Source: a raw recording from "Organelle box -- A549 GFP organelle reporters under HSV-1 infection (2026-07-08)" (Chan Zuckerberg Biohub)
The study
Live A549 human lung adenocarcinoma cells, each well carrying one GFP-tagged organelle marker, are left uninfected or infected with mCherry-tagged herpes simplex virus 1 (HSV-1) at MOI 3 and imaged on a spinning-disk confocal.

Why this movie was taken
It is one of 32 infected fields (wells B3, C3) filmed with this marker, alongside 18 uninfected control fields (wells A3, D3); nobody chose it for what it shows. This field is from infected well C3. Top left: GFP-tagged TOMM70, marking the mitochondrial outer membrane, as a maximum projection that may not span the whole cell depth. Top right: label-free phase reconstructed from brightfield, one plane. Bottom left: the virus's mCherry, which fills infected cells, one plane. Bottom right: Hoechst (DNA), one plane. There are only 7 frames, at 0, 3, 6, 9, 12, 15 and 18 h after virus was added; cells can move, divide or detach unseen between them. Scale 0.351 µm per pixel. Fluorescence is shown with gamma 0.7 and fixed contrast, and the brightest parts can saturate. Bleaching, drift and focus are not corrected.

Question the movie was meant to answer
Do mitochondria, cell shape, nuclei and the viral mCherry signal change over 18 h after HSV-1 is added, and if so when and in which cells?

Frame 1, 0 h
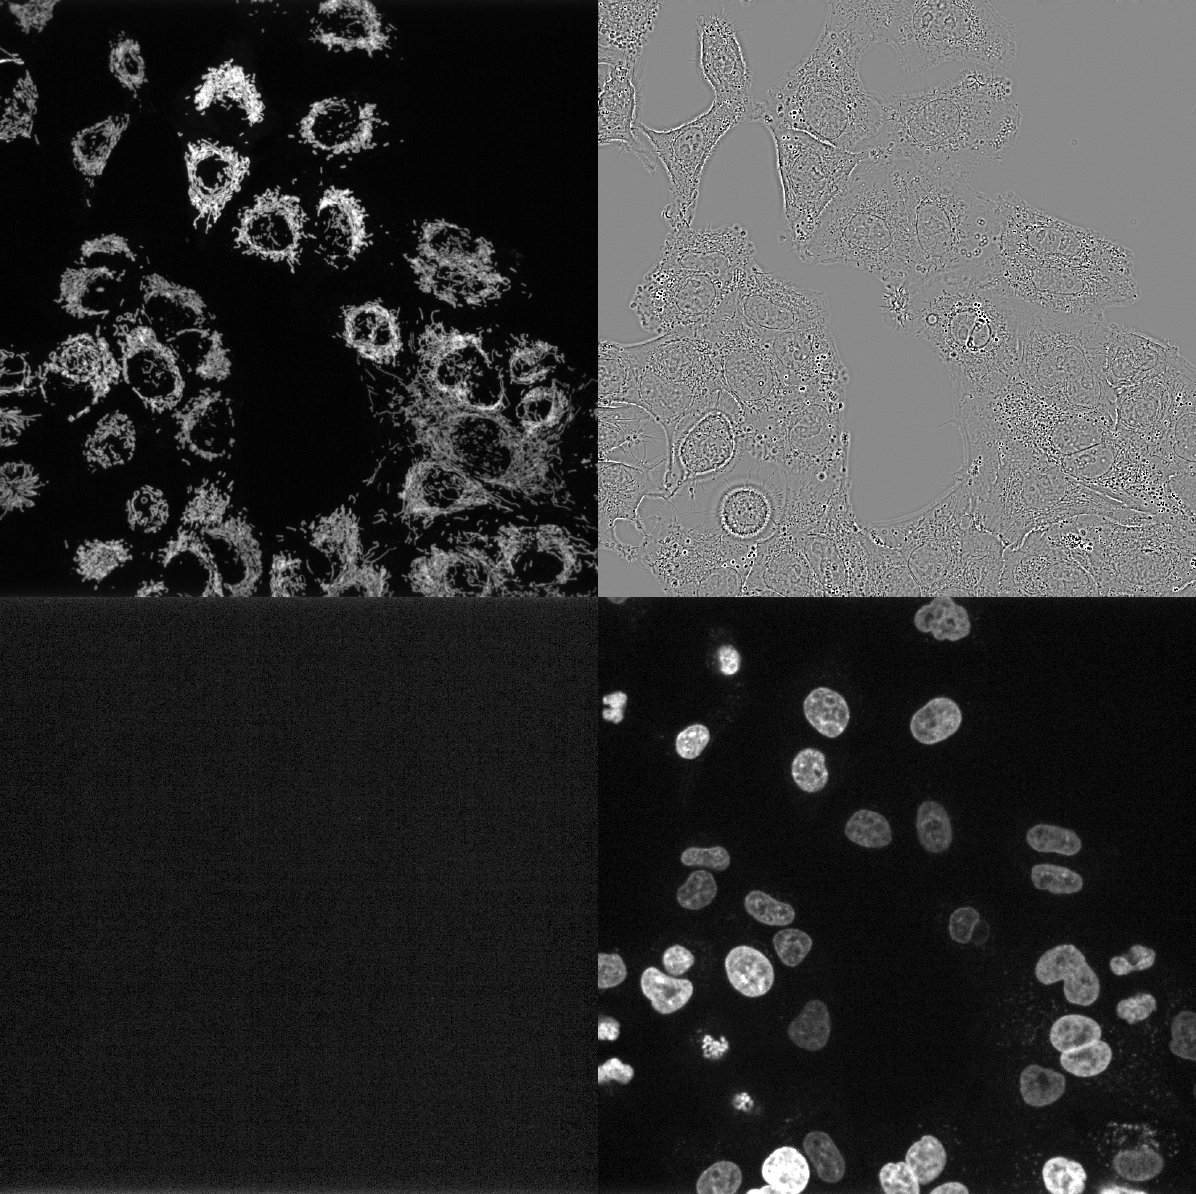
These A549 cells are lung-derived epithelial cells at the start of a possible HSV-1 infection, and nothing here yet shows that the virus has taken hold. mCherry is at background in every cell, as expected, since the reporter must be made from viral genomes that reach the nucleus. In other work, incoming capsids travel along microtubules to the nuclear pores and release their DNA, then immediate-early, early and late genes follow over hours. At MOI 3 with random delivery, about 95% of cells should receive at least one infectious particle, though not in synchrony.

TOMM70, an import receptor on the mitochondrial outer membrane, outlines networks maintained by fusion, fission and microtubule transport. Many cells hold crowded short rods and tubules around the nucleus, much as cells in the uninfected wells do, while spread cells beside the cell-free gap extend long, separate filaments to their edges. The cells are flat and adherent in patches, and most nuclei are smooth ovals with textured chromatin, some lobed or paired.

Two rounded cells at lower left have small, clumped DNA and short, punctate mitochondria. They could be entering mitosis or dying, but such an early time makes viral damage unlikely. The baseline is therefore already mixed, so later changes must be judged cell by cell.

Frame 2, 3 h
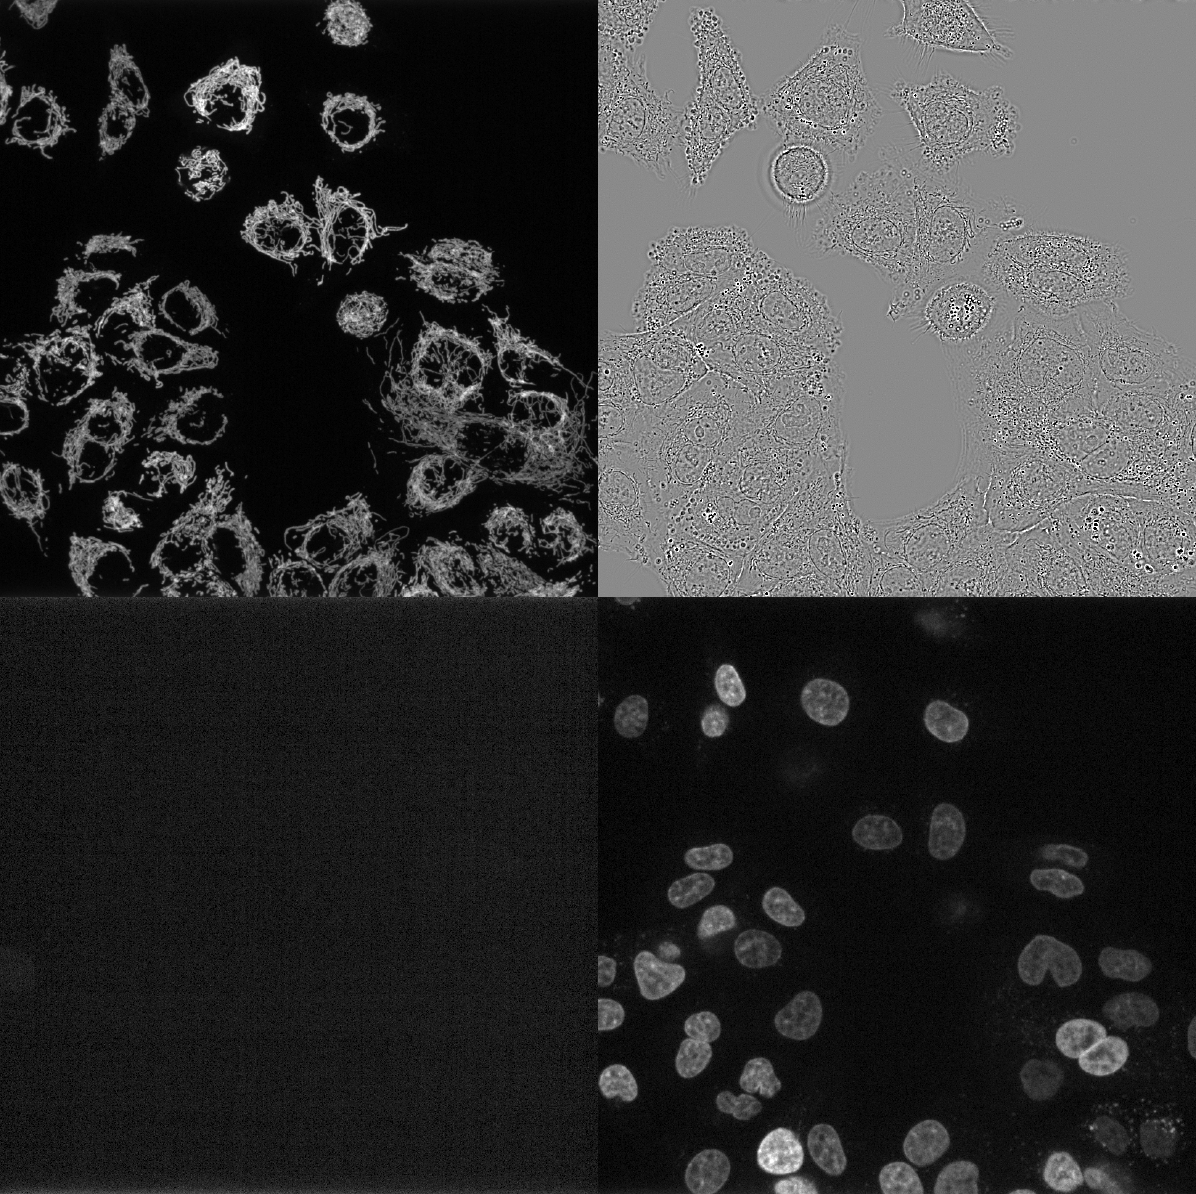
The cells are still dividing, and their mitochondria have lengthened, so the first response comes before any clear viral damage. The two rounded lower-left cells have given way to flat cells with paired, decondensed nuclei. This favours completed mitosis over the death left open earlier, though the divisions fell between frames.

TOMM70 now outlines longer, smoother tubules in many cells, notably the adjacent pair above the gap, where short rods prevailed. Fusion outpacing fission would explain this. Uninfected wells handled alongside show no such lengthening, while other infected fields do, so recovery from handling is unlikely. Early infection or exposure to the inoculum is the better guess; in U2OS cells HSV-1 also elongates and branches mitochondria (PMC9262197).

Two cells, one above the gap and one at its upper border, have rounded up. A third, at the top edge, is drawing in: its mitochondria have balled up, but its flat margin still holds on. DNA in all three has moved out of the Hoechst plane. Mitotic entry and detachment both remain possible. A very faint mCherry patch at the left edge, over a nucleus, may be the first viral expression; elsewhere mCherry stays at background.

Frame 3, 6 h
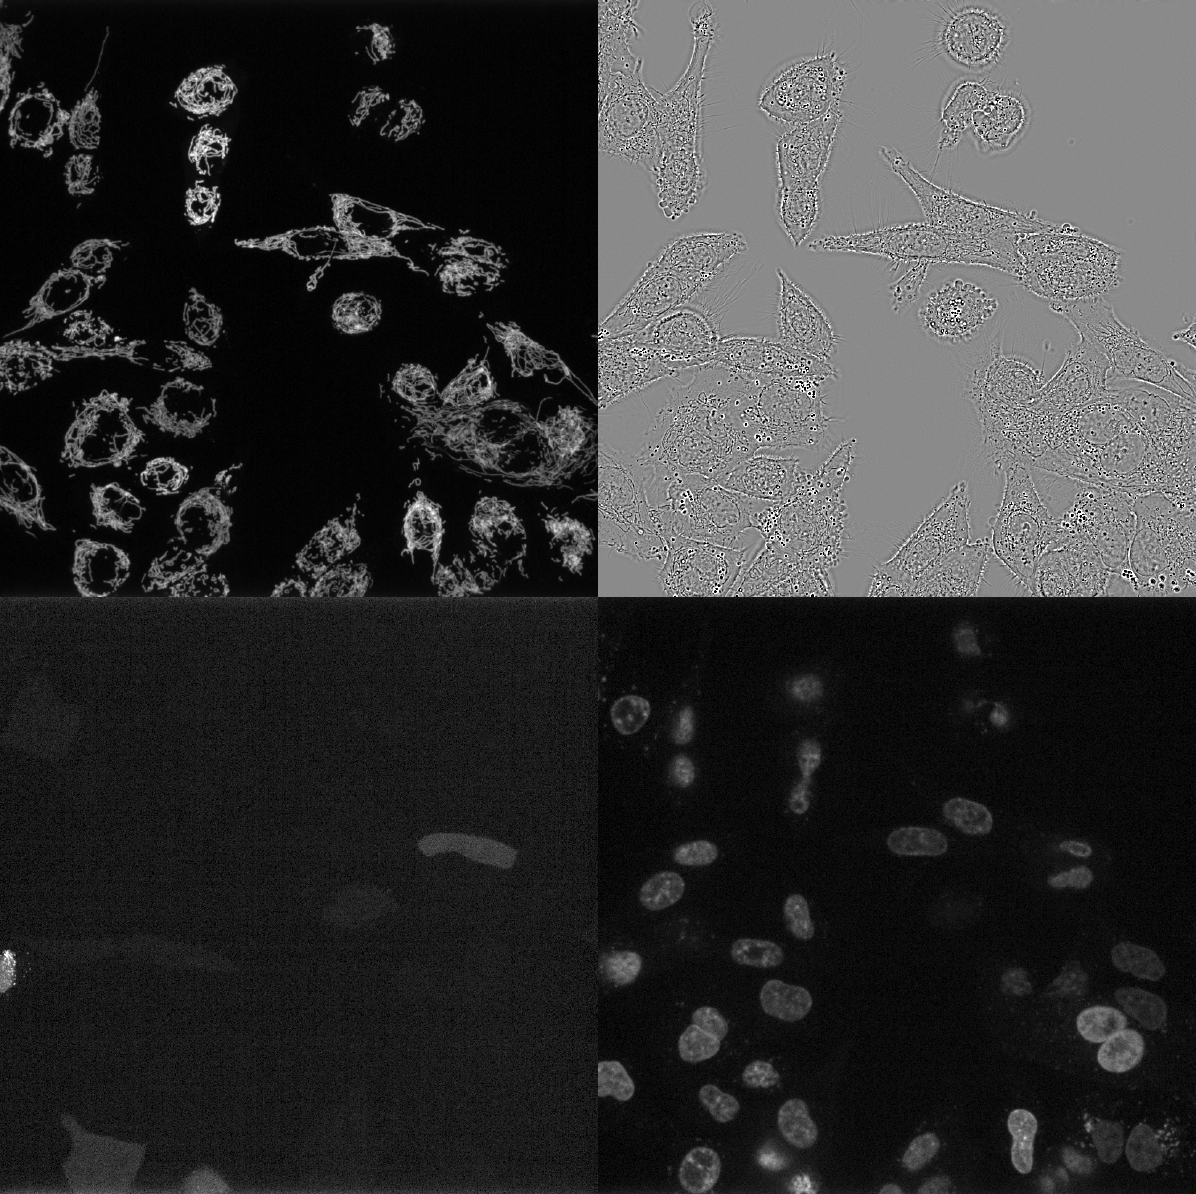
Viral gene expression is now under way in a minority of cells, and they are out of step. mCherry, which was nearly absent at 3 h, fills about half a dozen cells. The brightest lies at the left edge, where the earlier faint patch was, supporting that patch as real expression. Two positive cells, at upper left and at the lower edge, already have rim-bright nuclei with darker interiors, an early sign of replication compartments displacing host chromatin. In the touching pair right of the gap, only the upper cell is positive; its small, rim-bright nucleus may reflect the same change or a different focal level.

Cells across the layer have narrowed and pulled apart, including the mCherry-negative pair above the gap, now spindle-shaped. Uninfected layers instead keep spreading, so infection below mCherry detection is more likely than ordinary migration.

The rounded cells of 3 h have diverged. One has been replaced by two small adjoining cells with apparently bridged nuclei, so it probably divided. Another is still round and faintly mCherry-positive, favouring infection-related rounding. Above the gap, a cell that was spread at 3 h has contracted into two lobes, each with its own mitochondrial cluster, so it too may have divided. Mitochondria remain largely tubular, somewhat shorter in the positive pair member and its negative neighbour alike.

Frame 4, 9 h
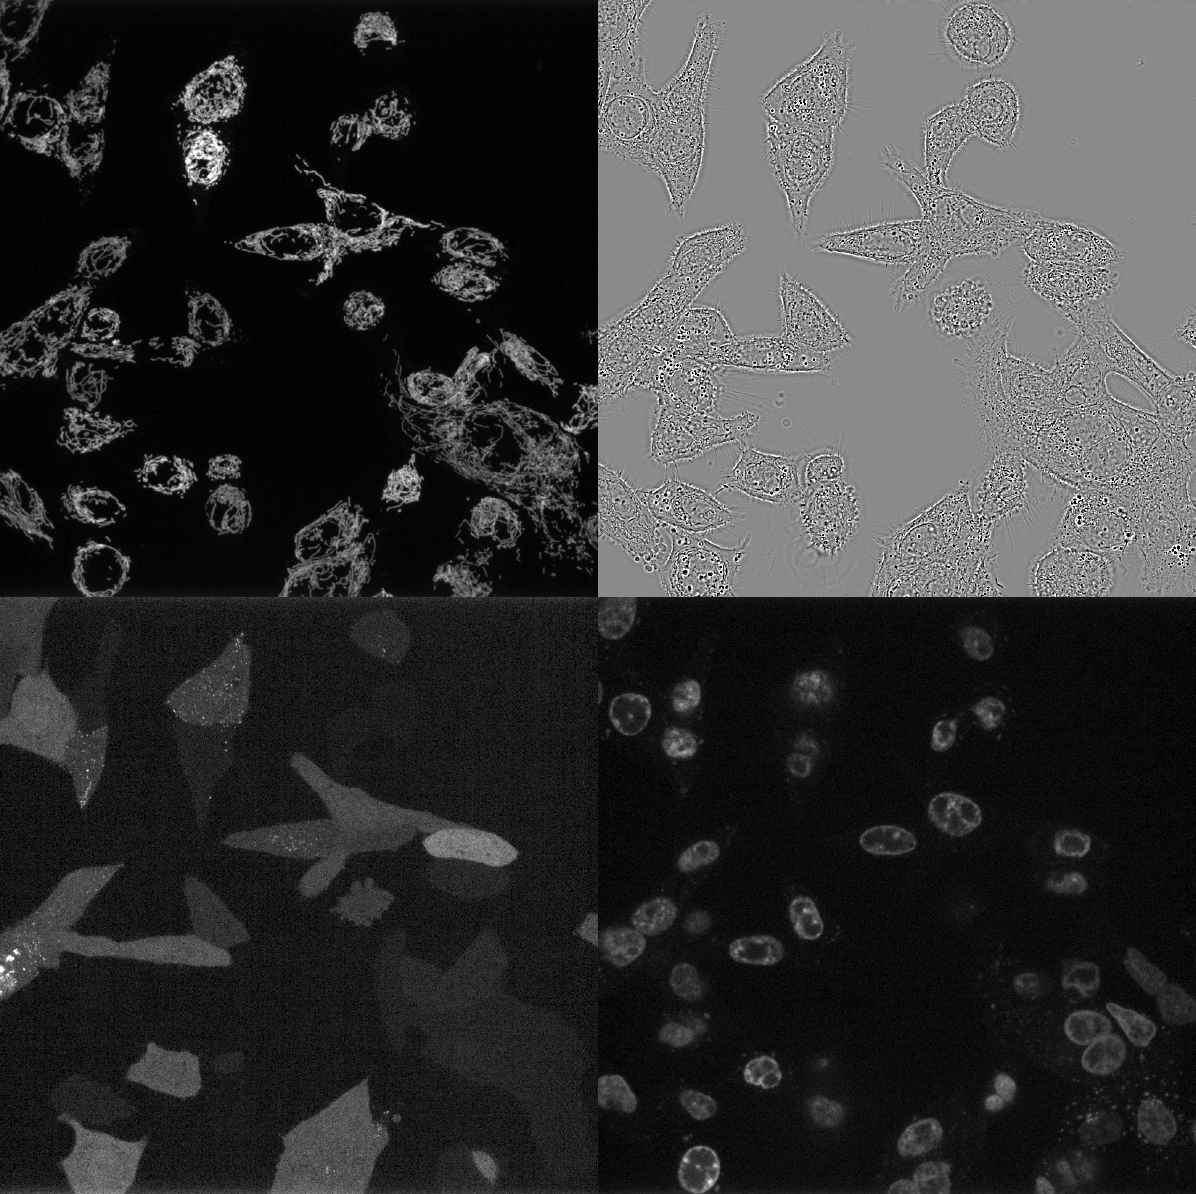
Viral gene expression has spread from a minority of cells to most of the layer, with about two thirds of nuclei now in mCherry-positive cells, still at very unequal levels, as expected if cells received different doses and started at different times. The spindle-shaped pair above the gap now fills with mCherry, so infection below detection at 6 h may have contributed to their narrowing.

Their nuclei, evenly textured at 6 h, now have bright rims and coarse strands around darker interiors; the strongly positive lower-left cell shows a similar rim. Viral replication compartments pushing host chromatin aside would explain this. The two-lobed cell above the gap now has two connected bodies whose nuclei are hollowing although their mCherry is barely above background, so nuclear change can run ahead of the reporter. The weakly positive sheet at lower right keeps mostly even nuclei.

Mitochondria remain largely tubular even in strongly positive cells, so fragmentation is not an early consequence here. Positive cells at lower left have contracted and separated further. mCherry puncta already gather at the tips of two upper-left cells and along their borders with neighbours, possibly viral assemblies on their way out, or lysosomes.

The two small cells I called daughters now share one outline and mitochondrial cluster around close-set nuclei, so cytokinesis may have failed.

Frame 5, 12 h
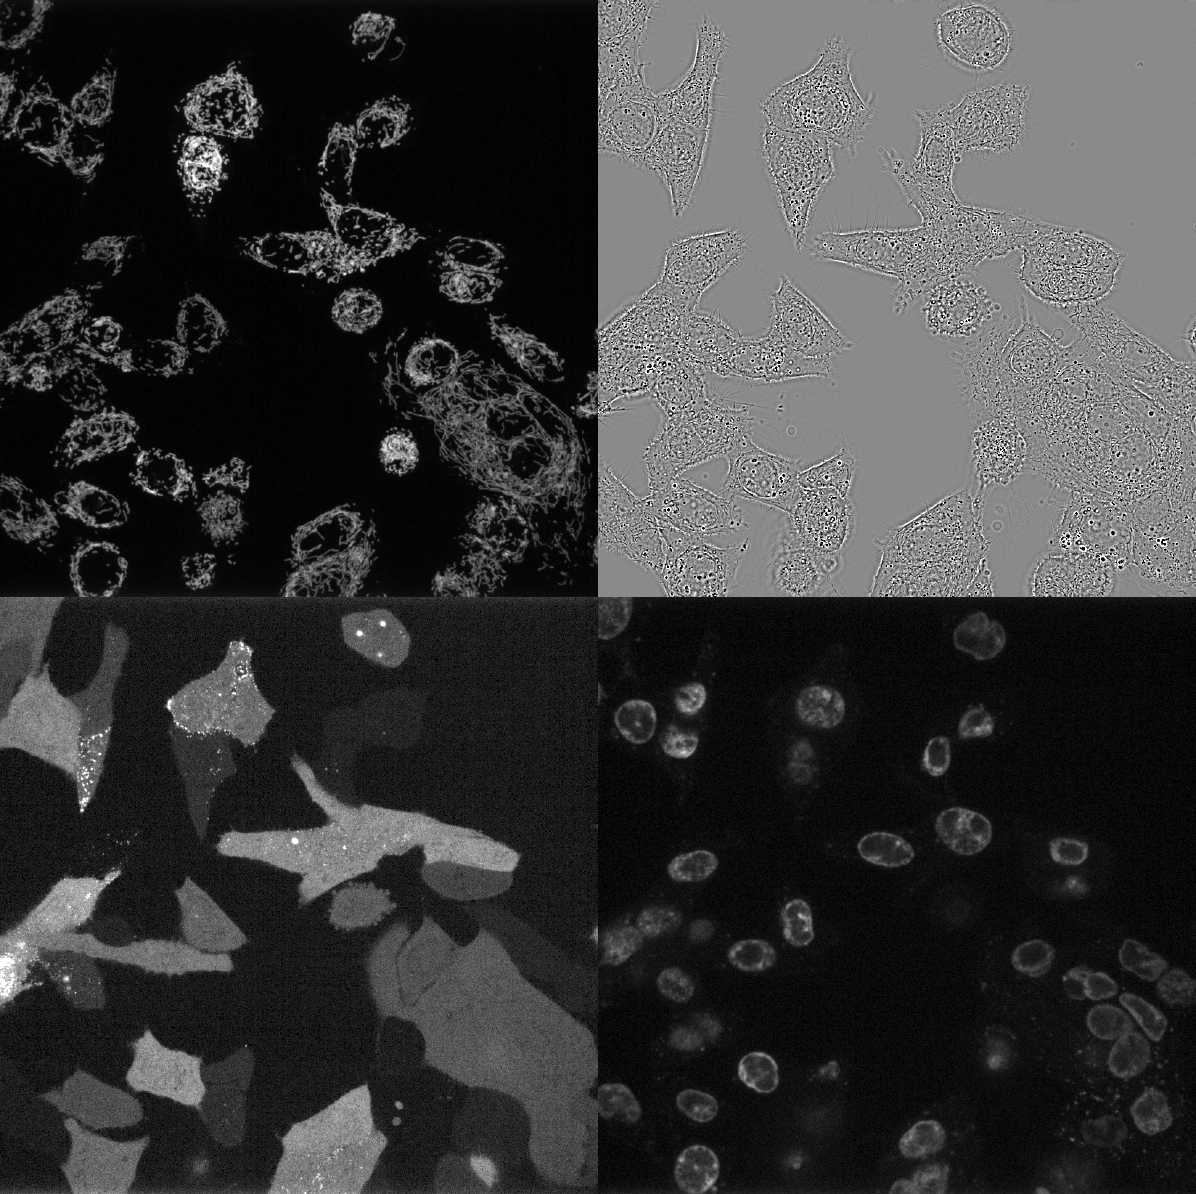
Viral protein keeps accumulating, and neighbouring cells at lower right have probably fused. mCherry rises in nearly every cell, most strikingly across this sheet, whose earlier weak signal now looks like a delayed start. At 6 h several cells there kept separate mitochondrial territories; now about five nuclei crowd together inside one filamentous network and one even mCherry fill, without borders between them. Viral glycoproteins on infected cell surfaces can fuse cells (PMC13556964), which fits a syncytium, though thin overlapping cells are not excluded.

Above the gap, the spindle-shaped pair has caught up with its brighter right-hand neighbour and their borders have faded; here independent accumulation is as plausible as fusion. mCherry puncta have brightened at cell tips and along one border with a dimmer neighbour, possibly assembled virus gathering for export, and the round top cell shows foci over its nucleus.

The strongly positive lower-left cell's nucleus changes from coarse and lobed to a smooth, rim-bright oval, consistent with merging replication compartments. Mitochondria are now shorter in the spindle-shaped pair, yet the sheet keeps long filaments.

One nearly mCherry-negative cell beside the sheet has rounded, through mitosis or detachment. The presumed daughters still share one outline, with abutting nuclei and adjoining mitochondrial rings, so they remain effectively one binucleate cell.

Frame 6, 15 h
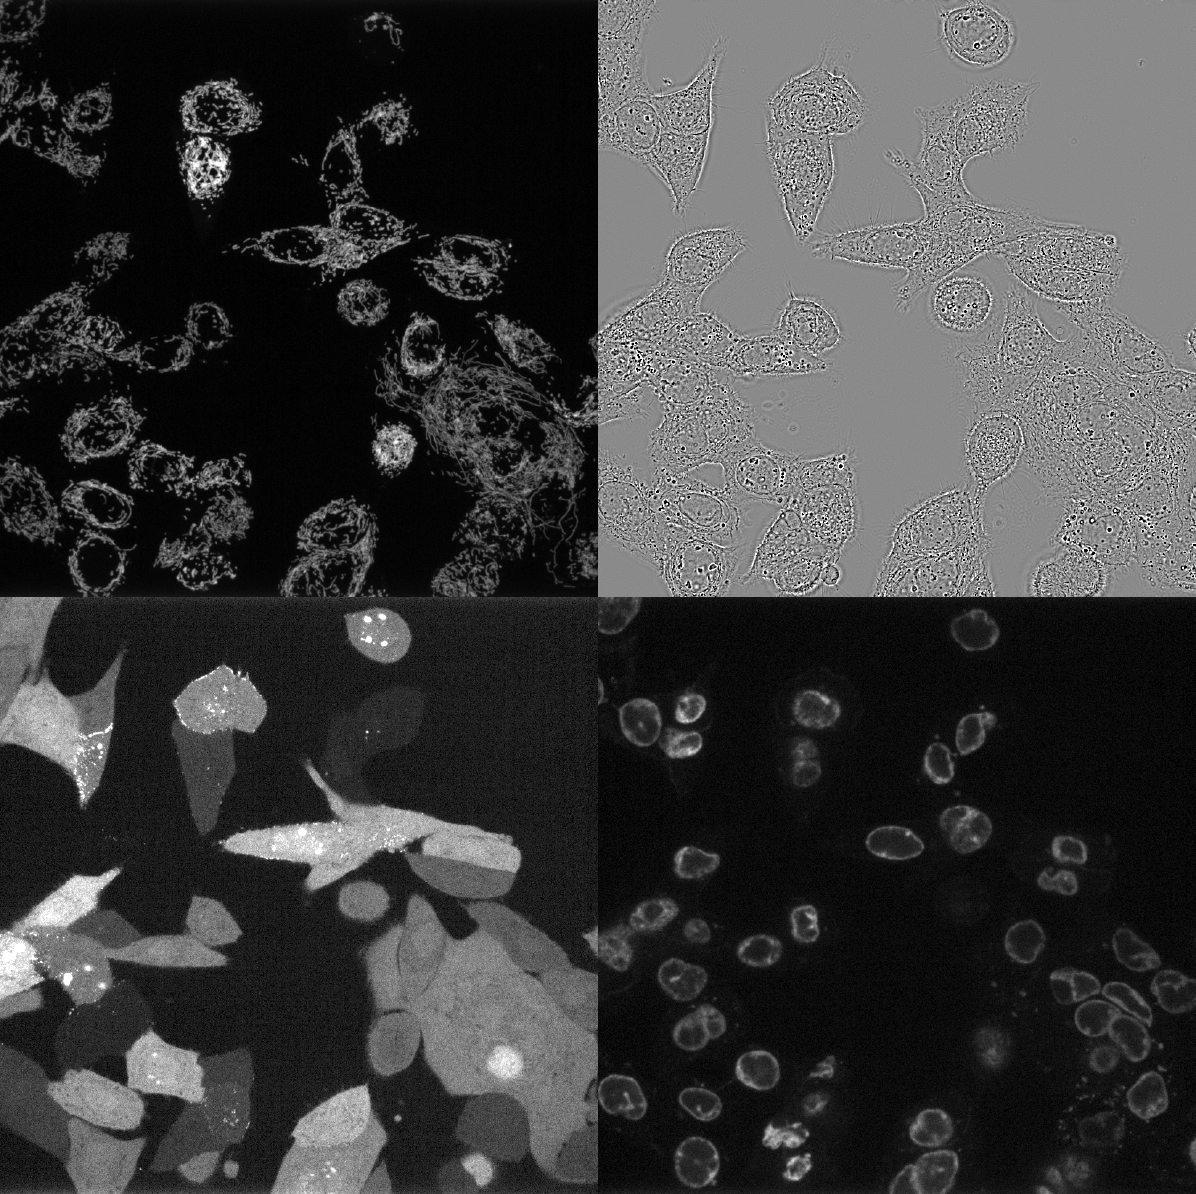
The infection has moved further into its late phase, with more viral protein concentrating inside nuclei and at cell borders. Large mCherry foci have grown over the nuclei of the top rounded cell, the left spindle-shaped cell and a mid-left cell. If the tag is on a structural protein, these may be capsid assembly sites; a tagged capsid protein can also aggregate in nuclei without capsids (PMC3432071). Elsewhere, puncta now form a near-continuous line between two upper-left cells and rim one contracted cell, as expected if virus is sorted to junctions and the surface.

Host chromatin becomes rim-bright with darker interiors in the top cell and across the sheet, consistent with expanding replication compartments. One mid-left cell shows the same rim and shortened mitochondria with mCherry still at background. The round cell beside the sheet stays round and is now mCherry-positive, which favours infection over mitosis. Two nuclei near the lower edge instead hold dense, coarse DNA clumps, perhaps dying cells settling into view.

In the fused-looking sheet, a strongly positive body about 11 µm wide surrounds a small nucleus, perhaps another infected cell lying on it or joining it.

Mitochondria stay short in the spindle-shaped pair and long in the sheet. The top cell shows only a few TOMM70 strands, through loss or because its mitochondria lie outside the projection. The pair's uneven mCherry argues against their fusion.

